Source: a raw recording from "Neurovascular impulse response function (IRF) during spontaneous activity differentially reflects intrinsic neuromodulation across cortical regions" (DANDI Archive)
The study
The authors use widefield imaging of dorsal cortex in awake, head-fixed mice to test whether the coupling between spontaneous neuronal activity and haemodynamics depends on neuromodulation.

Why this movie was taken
It is one of many resting-state recordings, not chosen for what it shows; no stimulus is given and no drug is mentioned for this file. Female Thy1-jRGECO1a mouse Thy1_332 has EEG electrodes and windows over both hemispheres, anterior up. Three panels show the same field: left, population neuronal calcium (jRGECO1a); middle, norepinephrine (GRAB-NE); right, total haemoglobin from reflectance (blood volume). Brighter is more, relative to each pixel's clip median, so absolute levels are lost; black is outside the exposed cortex. The clip covers 0-54 s in 181 frames, 0.3 s apart; the middle and right panels have every second frame interpolated. Maps are smoothed, and fluorescence is corrected for haemoglobin absorption, but vessel artefacts can remain; motion and bleaching were not corrected for this clip. Single cells are not resolved; spatial scale not recorded. Measured separately, pupil diameter rises from 32 to about 49% of eye diameter by 6-8 s, then is mostly 26-38% after 12 s; body movement is greatest at 2-4 s.

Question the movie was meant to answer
How do calcium, norepinephrine and blood volume vary over space and time at rest, and how do they relate to each other and to arousal?

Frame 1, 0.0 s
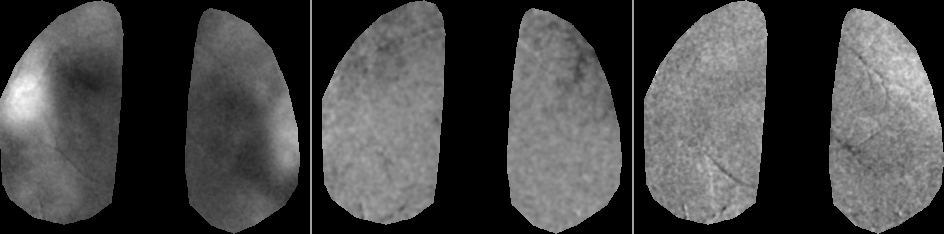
The dorsal cortex of an awake mouse couples three players here. Pyramidal neurons, the main cells expressing jRGECO1a from the Thy1 promoter, raise calcium when they fire together. Axons from the locus coeruleus release norepinephrine, which the GRAB-NE sensor binds outside cells. Pial and penetrating arterioles set the blood volume reported by total haemoglobin. In other work, local activity dilates arterioles through neuronal, interneuron and astrocyte signals, with blood volume lagging calcium by about a second or more, while norepinephrine rises with arousal and can constrict vessels. The recording asks how these signals vary without a stimulus, and whether norepinephrine alters the coupling.

At this moment, neurons in lateral cortex of both hemispheres are active, more strongly on the left, while the left anteromedial cortex is below its usual level. The lateral position suggests somatosensory cortex, perhaps whisker or face areas, with callosal or shared thalamic input pairing the sides. Norepinephrine is nearly uniform, with no matching hotspot. Blood volume is also fairly even, slightly raised in right anterolateral cortex and lower along some pial vessels, so it does not yet mirror the calcium patches; vessels may simply not have responded yet. The pupil is still small, before the movement.

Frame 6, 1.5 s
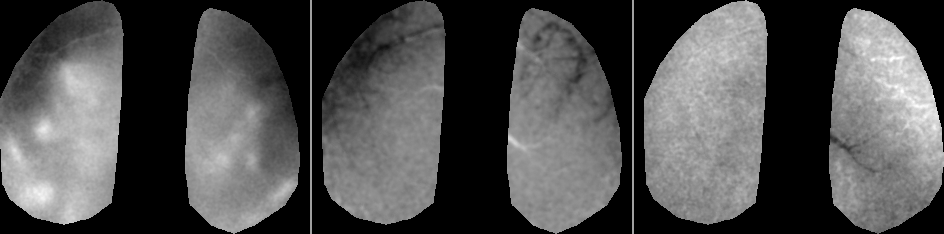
Cortical networks pass activity rapidly between areas, with the hemispheres roughly paired. Neuronal calcium appears in frontal cortex on both sides by 0.3 s, returns strongly to lateral, probably somatosensory, cortex at 0.9 s, then falls anteriorly as central and posterior patches rise by 1.5 s. Such bilateral shifts within a few hundred milliseconds fit callosal and thalamocortical signalling; they need not be one travelling wave.

Blood volume changes more slowly. In right anterolateral cortex it climbs from 1.2 s along branching vessels, probably dilating arterioles, after calcium there rose at 0.3-0.9 s. This lag suits neurovascular coupling. The left side, where calcium was at least as strong, fills too, but more diffusely and about two-thirds as much (about 1.0 against 1.4 uM in anterior cortex at 1.2 s), so either coupling or the measured haemoglobin is weaker there.

The norepinephrine signal shows no broad rise. Its anterior decline follows vessels and coincides with the filling on both sides, and a bright medial streak on the right matches a vessel dark for haemoglobin, so residual absorption or early movement is likelier than local transmitter change.

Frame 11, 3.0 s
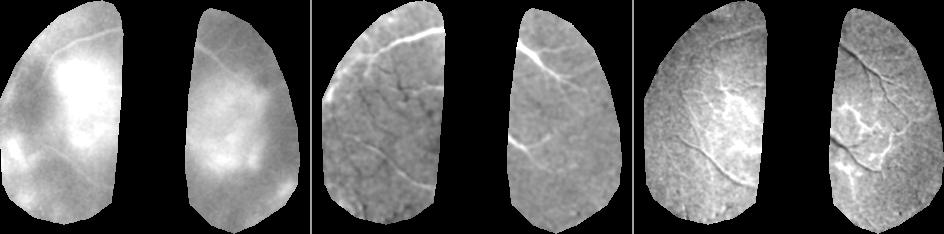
Neurons in medial and central cortex are now in a sustained bilateral burst, stronger on the left, replacing the brief patches seen earlier. Calcium climbs steeply there by 1.8 s and stays high to 3.0 s, while neighbouring left anterolateral cortex stays low. The position and overlap with the main movement period suggest motor and limb somatosensory areas, carrying motor commands, sensory feedback or both.

Blood volume follows: branching vessels, probably pial arterioles, fill over left medial cortex from about 2.1-2.4 s, then tissue between them brightens by 3.0 s. Right medial branches also fill as the earlier anterolateral rise fades. The sub-second to one-second lag and shared location fit neurovascular dilation, although movement-related arousal could contribute.

The norepinephrine signal recovers anteriorly but shows no clear cortex-wide rise. Its brightest changes lie along large vessels that darken for haemoglobin, so absorption or brain motion remains likelier than release.

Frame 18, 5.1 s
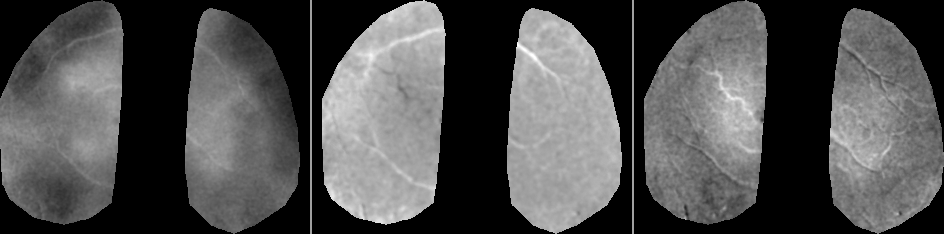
The medial burst outlasts the first peak of movement, then ends quickly. Neuronal calcium over medial cortex stays high on both sides until 3.9 s, halves by 4.2 s and is near baseline by 4.8 s, a decline that includes the indicator's own slow decay. Activity then reappears briefly in lateral, probably somatosensory, cortex on both sides at 4.8 s, and by 5.1 s shifts to weaker medial patches while anterior and posterior areas go quiet.

Blood volume outlasts the calcium. It is strongest near 3.6 s and stays raised over medial cortex at 4.2-4.8 s. It has largely faded on the right by 5.1 s, leaving a filled left medial vessel, probably an arteriole, and nearby tissue. That tail fits slow vessel relaxation after the neurons stop.

Norepinephrine begins its first broad rise, in both hemispheres, between 4.8 and 5.1 s, as the pupil dilates. Locus coeruleus release is plausible, but falling haemoglobin could contribute, and the left medial dip at 4.2-4.8 s overlies the filled vessel. Blood volume began falling before this rise, so norepinephrine constriction need not have started it.

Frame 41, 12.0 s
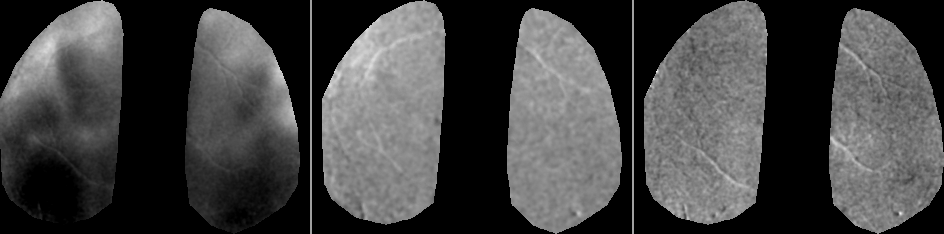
The aroused state peaks, then relaxes. Norepinephrine signal surges across both hemispheres to more than 2% above its clip median at 5.4 s, just as blood volume drops below its own, dips at 6.0 s, peaks again at 7.2 s and then subsides to a small excess at 8.4-9.6 s. Both peaks fall near the pupil's widest dilation, as expected if the locus coeruleus drove them. The second comes with little haemoglobin change, so absorption explains it poorly; the first may be partly absorption. From 9.6 to 12.0 s the signal only see-saws by about 1% against haemoglobin.

Neurons turn quiet during this high-norepinephrine phase. Calcium falls cortex-wide at 6.6 s, deepest in left lateral cortex, and stays subdued to 7.5 s. It then alternates between areas: anterolateral and posterior patches at 8.4 s, strong bilateral lateral activity at 9.0-9.9 s, and by 12.0 s anterolateral activity with a deep posterior trough, probably including visual cortex. Large synchronous swings are known at lower arousal.

Blood volume over left medial cortex has subsided by 6.6 s; the right medial rise lingers. At 10.8 s right lateral tissue and right-sided vessels fill, about 1.2 s after the lateral calcium burst, whereas the left lateral rise is about half as large despite similar calcium.

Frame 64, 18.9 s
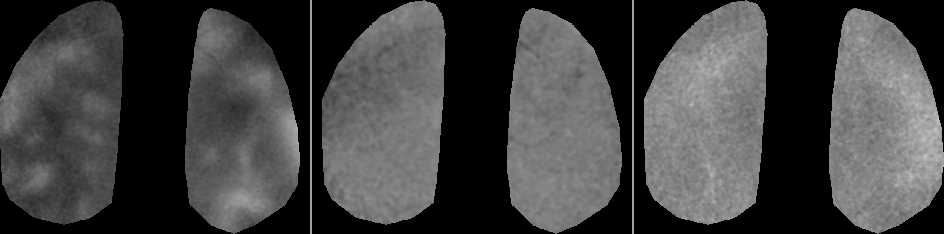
Cortical populations swing between shared quiet and synchronous firing, as expected at lower arousal with a smaller pupil. Neuronal calcium refills the posterior trough by 13.2 s and evens out by 14.4 s. A brief lateral burst on both sides at 15.0 s then gives way to a broad trough, deepest at 16.8 s in lateral and anterior cortex and interrupted only by small patches. A strong bilateral burst follows in lateral, probably somatosensory, cortex at 17.7 s. At 18.6 s right lateral neurons fire again, more intensely and with little matching activity on the left, so the usual pairing of the sides can fail; by 18.9 s only small patches and a remnant at the right lateral edge are left. Shared thalamic or callosal drive could explain the paired bursts, but the one-sided burst needs drive reaching mainly one hemisphere.

Blood volume again follows with roughly a second's delay. Right medial vessels and tissue fill at 13.8-14.4 s, after moderate central activity. Right lateral tissue rises at 18.6-18.9 s, suiting the stronger right-sided firing; the left rise is more diffuse and anterior.

Norepinephrine is high at 13.2 s when haemoglobin is low, falls as blood returns by 13.8 s, rises again at 17.4 s just before the burst, and is low by 18.6 s. Norepinephrine constriction could produce this opposition, but so could residual absorption, especially along vessels, so locus coeruleus release remains uncertain.

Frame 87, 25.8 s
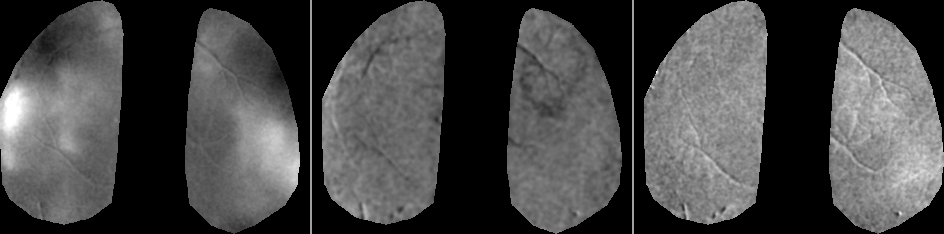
Neuronal populations keep alternating between shared bursts and quiet, with the hemispheres loosely paired. Calcium rises across medial and posterior cortex on both sides at 20.1 s, subsides, then returns in lateral, probably somatosensory, areas at 22.2-23.4 s. A deep trough at 24.6 s, strongest in left medial cortex, gives way to an intense bilateral lateral burst at 25.8 s, perhaps as thalamic or callosal drive re-engages both sides.

Right medial arterioles probably dilate after the first burst: branches and nearby tissue fill at 21.3 s, while left cortex responds weakly despite similar calcium, again showing uneven coupling. Right posterolateral blood volume at 25.8 s is more likely a response to earlier activity there than to the current burst. From 24.6 s, paired light-dark vessel edges suggest slight brain displacement, so those outlines need not be dilation.

Norepinephrine peaks at 22.2 s, especially in left anterolateral cortex, then falls unevenly by 25.8 s. Because that peak coincides with low haemoglobin and traces vessels, residual absorption could explain part of it, though locus coeruleus release remains possible.

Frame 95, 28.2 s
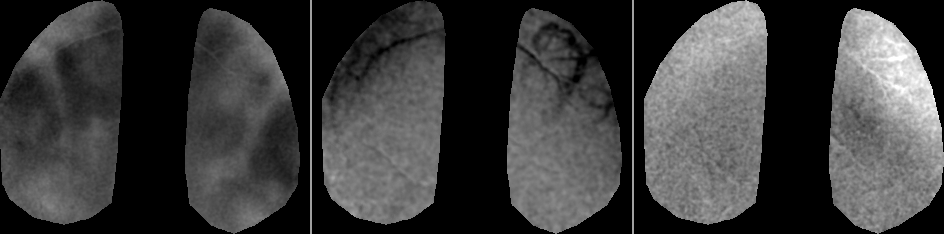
Neuronal populations pass activity forward, then fall briefly silent. The bilateral lateral calcium burst shrinks by 26.1 s as its left part shifts anteriorly. By 26.4 s frontal and anterolateral cortex, perhaps including motor areas, fires strongly on both sides while lateral cortex drops into a trough, and this frontal activity returns at 27.0-27.3 s. A second lateral burst at 27.9 s, larger on the left, is gone by 28.2 s, leaving broad low calcium. The order fits sensory-to-motor spread, but separate thalamic drives could produce it too.

Blood volume follows the same path. It rises in right posterolateral and, less visibly, left lateral cortex at 26.4-27.0 s after the lateral burst, then climbs anteriorly on the right from 27.0 s, with branching arterioles and tissue filling through 28.2 s, about a second behind frontal calcium. The left frontal rise is faint.

Norepinephrine signal darkens over anterior cortex on both sides, starting in left lateral cortex by 26.4 s, along midline-directed trunks that are probably veins, their finer branches and the tissue between, while posterior tissue changes little. That pattern, following where blood arrives, more likely marks absorption than less release. If so, left vessels also fill, and the earlier left-right differences in coupling may be partly overstated by the haemoglobin map.

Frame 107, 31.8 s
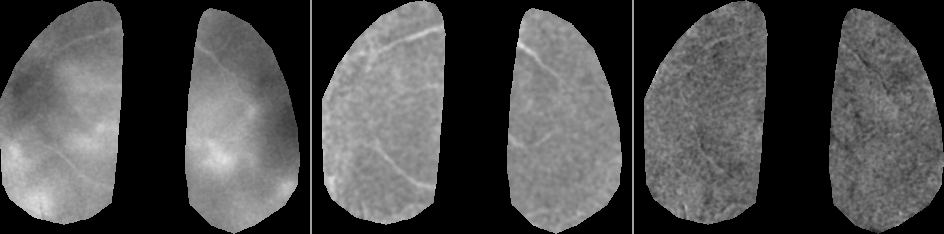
Neuronal populations leave their shared silence in steps. Calcium falls further by 28.8 s, deepest in left central and right medial and lateral areas. At 29.1 s a brief burst breaks the silence in left lateral cortex, with paired anteromedial activity and only weak activity at the right lateral edge. Quiet returns by 29.4 s, then activity re-engages at 30.0 s in posterolateral cortex on both sides, more strongly on the left, and in right medial cortex. By 31.8 s it fills medial and central cortex bilaterally while anterolateral areas stay low, probably through recurrent or thalamic drive.

The right anterior arteriolar response drains by 30.0 s, after its frontal drive has ended. Blood volume then jumps across both hemispheres at 30.6 s, with medial branches filled, but drops below baseline by 31.8 s. This burst is too broad and brief to match the calcium patches alone, so a systemic blood-pressure or breathing change, or vasomotion, may contribute.

Norepinephrine signal rises broadly by 31.8 s as haemoglobin falls, and large vessels turn bright, while the pupil widens from its smallest size. Locus coeruleus release with constriction could do this, but the vessel pattern shows that absorption contributes.

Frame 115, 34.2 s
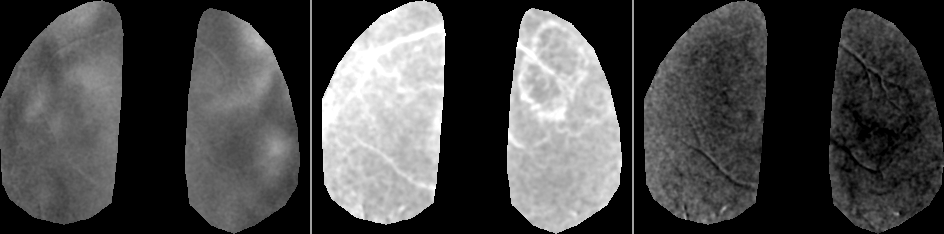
The cortex enters a strong state change: norepinephrine signal surges while blood leaves the tissue, a possible locus coeruleus burst. Before it, the medial calcium burst fades by 32.7-33.0 s, leaving left lateral patches. Anterolateral neurons fall quiet at 33.3-33.9 s, most deeply on the right, then rebound at 34.2 s in anterior cortex on both sides and right lateral cortex.

Blood volume recovers modestly and broadly by 33.0 s, about a second behind the medial burst, then drops steeply by 33.9-34.2 s. The loss is deepest along branching right central vessels, probably constricting arterioles. Light-dark edges on other vessels suggest the brain also shifts.

Norepinephrine signal, already raised since about 32 s, jumps by about 2% in both hemispheres between 33.6 and 34.2 s, most over left cortex and right anterior loops. The pupil has widened from 26% at 28-30 s to 35% at 32-34 s, which supports release independently of blood; in other work noradrenergic axon activity leads such dilations by about a second (PMC5105162). Absorption still probably adds to the jump. Larger norepinephrine on the left, where haemoglobin falls less, need not rule it out, because left haemoglobin swings are generally smaller. Near-simultaneous onset leaves cause and effect unresolved.

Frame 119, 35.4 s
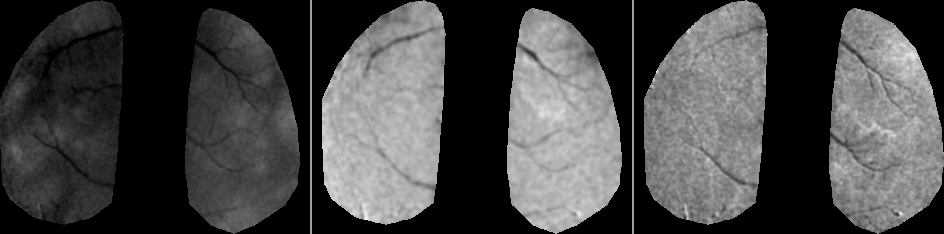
The blood-volume fall reverses abruptly, so the emptying is a brief vascular or mechanical transient rather than sustained norepinephrine constriction. Blood volume sinks to its lowest at 34.8 s, deepest on the right (about -2.2 against -1.5 uM), then returns above baseline in both hemispheres by 35.4 s. A branching right central vessel that had emptied early, probably an arteriole, now stands out as filled. Vessel rebound or a blood-pressure change could contribute, but so broad a reversal within 0.6 s also suggests brain movement, although recorded body movement is small.

Norepinephrine signal stays high until 34.8 s, then falls as haemoglobin returns, and large vessels turn from bright to dark. That tight mirror image points to absorption in part of the surge. Yet tissue stays about 1% above baseline at 35.4 s although blood is no longer low, so some release, in keeping with the wider pupil, remains likely.

Before the reversal, neurons fire in small anterolateral patches on both sides and in left lateral cortex at 34.5 s, then broadly in medial and posterior cortex as anterolateral areas quieten at 34.8 s. The cortex-wide calcium drop at 35.1-35.4 s, with vessels darkening, probably mixes shared silence with absorption or movement; weak lateral patches remain.

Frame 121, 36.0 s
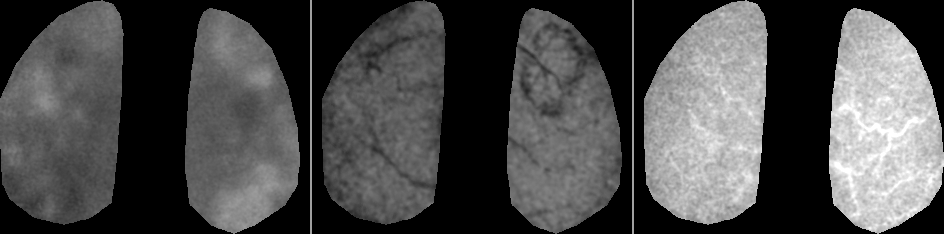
The cortex is refilling with blood: total haemoglobin keeps climbing in both hemispheres, strongest on the right, where central and posterior branches, probably dilating arterioles, light up by 35.7 s and the tissue between them by 36.0 s. Such continued filling along branches makes movement a less complete explanation for the reversal. A dilatory rebound or a blood-pressure rise fits a response this broad, perhaps added to the earlier medial and posterior firing.

Norepinephrine signal falls steeply in both hemispheres, by about 3% in 0.6 s. Less locus coeruleus release could relax vessels, but absorption by the incoming blood would give the same opposition. The right anterior loops, bright during the surge, are now dark without matching haemoglobin branches; they exaggerate whatever the surrounding norepinephrine signal does, so they are probably a fixed feature of the window or sensor expression rather than local release.

Neurons recover from the apparent silence, firing in lateral cortex on both sides at 35.7 s, then in left lateral, right anterolateral and right posterior patches by 36.0 s. Vessel shadows fade simultaneously, so part of the overall calcium recovery is probably optical.

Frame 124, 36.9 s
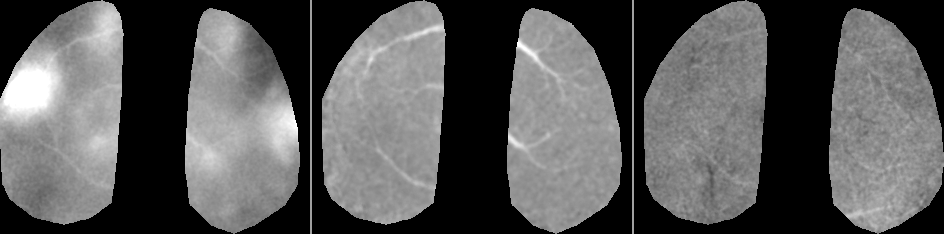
The refilled cortex now empties again. Total haemoglobin has fallen by more than a third in both hemispheres together by 36.6 s, and is near baseline by 36.9 s, as the branching right central arteriole fades and disappears. As it fades, smoother vessels reaching the midline brighten, most clearly right anteriorly; these are probably veins, so blood may be passing downstream. A second swing this fast and broad fits a systemic pressure or vasomotor oscillation better than local coupling.

Norepinephrine signal recovers broadly and the right anterior loops vanish. Locus coeruleus release with constriction is possible, but right anterior vessels brighten for haemoglobin and norepinephrine together at 36.6 s, suggesting imperfect correction or movement.

Neurons go from a left anteromedial trough at 36.3 s to an intense left lateral, probably somatosensory, burst at 36.9 s, with weaker right lateral and paired medial activity. Recruitment within 0.3 s suggests synchronous thalamic or callosal drive; this burst follows the blood loss, so did not cause it.

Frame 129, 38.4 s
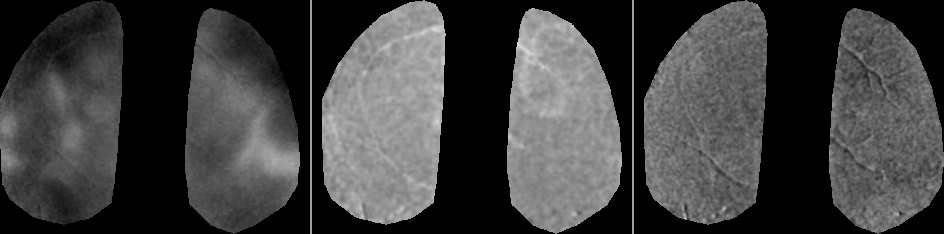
The left lateral burst was brief and leaves little vascular trace. Its calcium is gone by 37.2 s, passing to a weak central band, and both hemispheres are quiet by 37.8 s. Neurons then re-fire at 38.1 s in left anterolateral and right lateral cortex. By 38.4 s anterior cortex is deeply quiet on both sides, while right activity persists posterolaterally, perhaps spreading locally or driven by another thalamic input.

Blood volume dips further at 37.2 s and recovers broadly by 37.8 s, strongest in right posterolateral cortex, but left lateral cortex shows no focal filling 0.9-1.5 s after its burst. Coupling there was weak or masked by the global swing. Paired light-dark vessel edges at 38.4 s suggest brain displacement.

Norepinephrine signal rises as haemoglobin dips, but tissue stays bright through haemoglobin's recovery while vessels fade. That favours some locus coeruleus release beyond absorption, which could have blunted dilation. The right anterior loops return without haemoglobin counterparts, supporting a fixed optical artefact.

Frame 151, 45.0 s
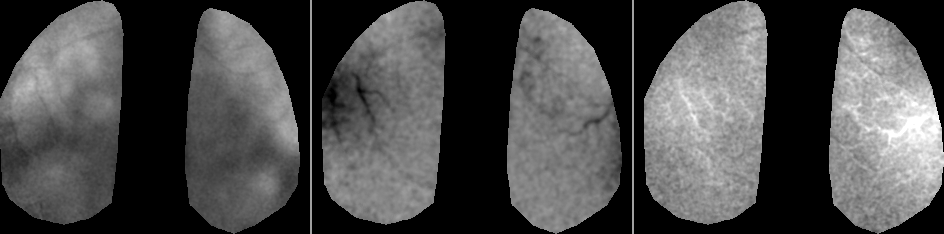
Lateral cortex now gives the clearest neurovascular response of the clip. First both hemispheres lose blood, lowest at 39.6 s, as norepinephrine signal rises to about 2%; by 40.2 s both have reversed. Lateral neurons on the right and posterolateral patches fire at 39.3-39.6 s, and right posterolateral blood volume fills by 40.5 s. A strong left-dominated lateral burst at 40.8 s brings no focal filling. Then repeated intense bursts engage lateral, probably somatosensory, cortex from 43.2 to 44.4 s: both sides at 43.2 s, mainly the right at 43.8 s, both again at 44.1-44.4 s. From 44.4 to 45.0 s blood fills the right side along a branching trunk from the lateral edge, probably a dilating middle cerebral artery branch. Repeated firing may succeed where single bursts fail. Left branches fill about half as much (0.9 against 1.8 uM), although left calcium was as strong, so a weaker burst does not explain the difference. The midline-directed vessels, which darken at 39.6 s, stay separate from this response, supporting veins.

Norepinephrine signal darkens along the filling arterioles on both sides, so absorption is likely. It falls most in left lateral tissue, where haemoglobin rises less; a haemoglobin map that underreports left filling, and so undercorrects the fluorescence, would explain both. By 45.0 s neuronal activity has moved forward, leaving posterior cortex quieter.

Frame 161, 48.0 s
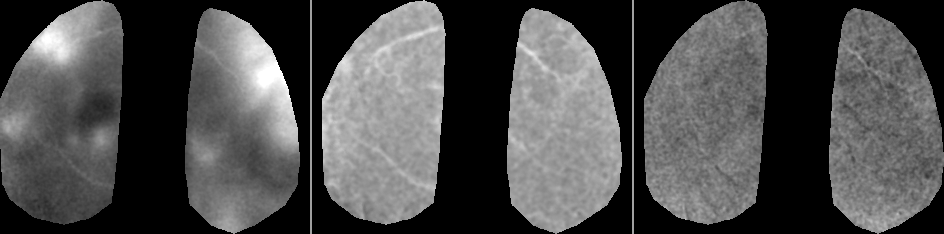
The lateral vascular response spreads into a bilateral filling, then drains. Left arteriolar branches and right anterolateral tissue stay full at 45.6-45.9 s, blood volume peaks at 46.2 s, fades from 46.5 s, and both hemispheres are low by 48.0 s. The filling follows the lateral burst and forward spread of activity by one to two seconds, fitting neurovascular dilation, though its breadth suggests systemic or vasomotor input too.

Norepinephrine signal plunges to its lowest at 45.6 s, deepest in left lateral and anterior cortex and along vessels. Its branching pattern marks absorption, yet it is already recovering at 46.2 s while blood is still rising, so absorption by total haemoglobin cannot explain the whole dip; movement, oxygenation or a true transient change in norepinephrine could add. Left arterioles stay dark after midline-directed veins brighten, consistent with slower arteriolar relaxation. By 48.0 s the signal is above baseline as blood falls and the pupil widens slightly, so late locus coeruleus release with constriction is possible.

Neurons drop into a lateral and anterior trough at 45.3 s, shift to medial and posterior cortex by 45.9 s, then hold an even, slightly raised level across the cortex at 46.8-47.1 s. Left anterior neurons strengthen at 47.4 s, and by 48.0 s intense bursts occupy left anterior and right anterolateral-to-lateral cortex, without vascular filling yet.

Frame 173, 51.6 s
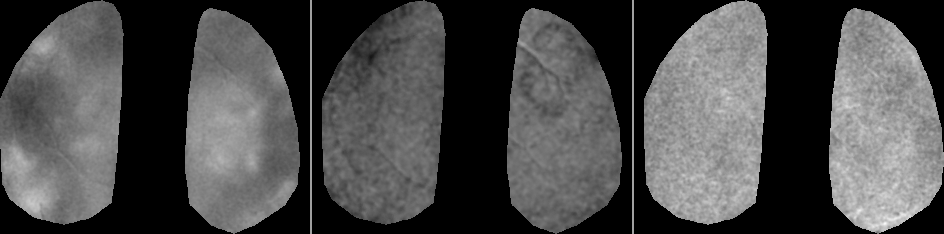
The cortex passes from shared quiet into a brief bilateral burst, while blood drains and then refills. The anterior and lateral calcium bursts are gone by 48.6 s. Lateral cortex is in trough on both sides at 49.2 s and anterolateral cortex at 49.8 s, then at 51.0 s medial and posterior neurons fire together across both hemispheres, probably through shared thalamic or callosal drive. By 51.6 s this has weakened, leaving left posterolateral activity.

Blood volume is lowest centrally at 48.6 s. It recovers from the lateral edges by 49.2-49.8 s, perhaps partly answering the earlier bursts, and reaches right central and left posterior arterioles by 50.4 s. This refilling precedes the medial burst. The broad rise at 51.6 s could include an early response to it, but systemic or vasomotor input is likely too.

Norepinephrine signal falls during refilling, rebounds as veins brighten at 51.0 s, then plunges. Such rapid reversal favours absorption or movement over release, though release during the blood-poor phase remains possible.

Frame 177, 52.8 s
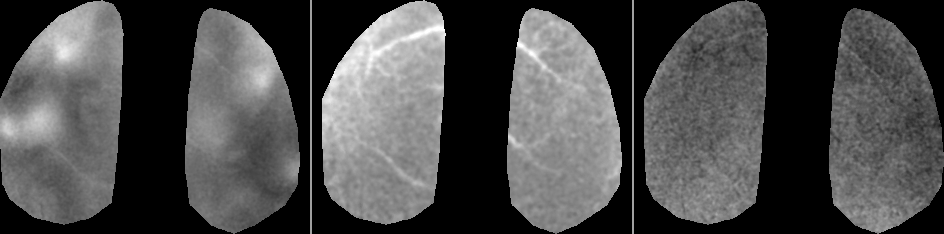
The cortex drains of blood as its neurons start a new bilateral burst. Total haemoglobin stays high at 51.9 s, with right medial branches filled about a second after the medial burst, as neurovascular coupling predicts. By 52.2 s midline-directed vessels, probably veins, stand out while tissue fades, perhaps as blood passes downstream. Both hemispheres are low by 52.8 s, especially anteriorly; so broad a fall suggests systemic or vasomotor input.

Norepinephrine signal rises first along veins, then steeply in tissue by 52.5-52.8 s, most in left anterolateral cortex. Locus coeruleus release with constriction is possible, but the same veins brighten for haemoglobin, norepinephrine and calcium at 52.2 s, pointing to imperfect correction or movement.

Neurons first quieten in left posterior cortex and re-engage in right anterolateral cortex at 51.9 s. Left anterior and anterolateral neurons fire by 52.5 s beside a left medial trough, and an intense left lateral, probably somatosensory, burst joins by 52.8 s. Blood was already falling, so any vascular response should come later.

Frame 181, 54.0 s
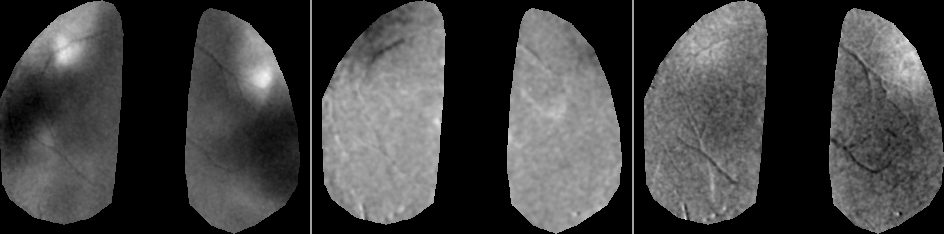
The cortex ends the clip with its clearest bilateral match between sustained firing and local filling. Neurons in left anterior and right anterolateral cortex, active since about 52.5 s, stay active through a dip at 53.7 s and strengthen by 54.0 s. Blood volume is still low at 53.4 s, then rises over both foci by 53.7-54.0 s, more strongly on the right. A lag of just over a second fits neurovascular dilation, here more local than the recent global swings. The left lateral burst, in contrast, collapses into a trough by 53.1 s and brings no clear local filling yet; perhaps it was too brief. Lateral cortex is deeply quiet on both sides at 54.0 s, possibly a shared down-state.

Norepinephrine signal fades broadly, and midline-directed veins lose their brightness. It darkens most along branches in left anterior cortex, where blood fills, so residual absorption is likely, though reduced locus coeruleus release could also permit dilation.

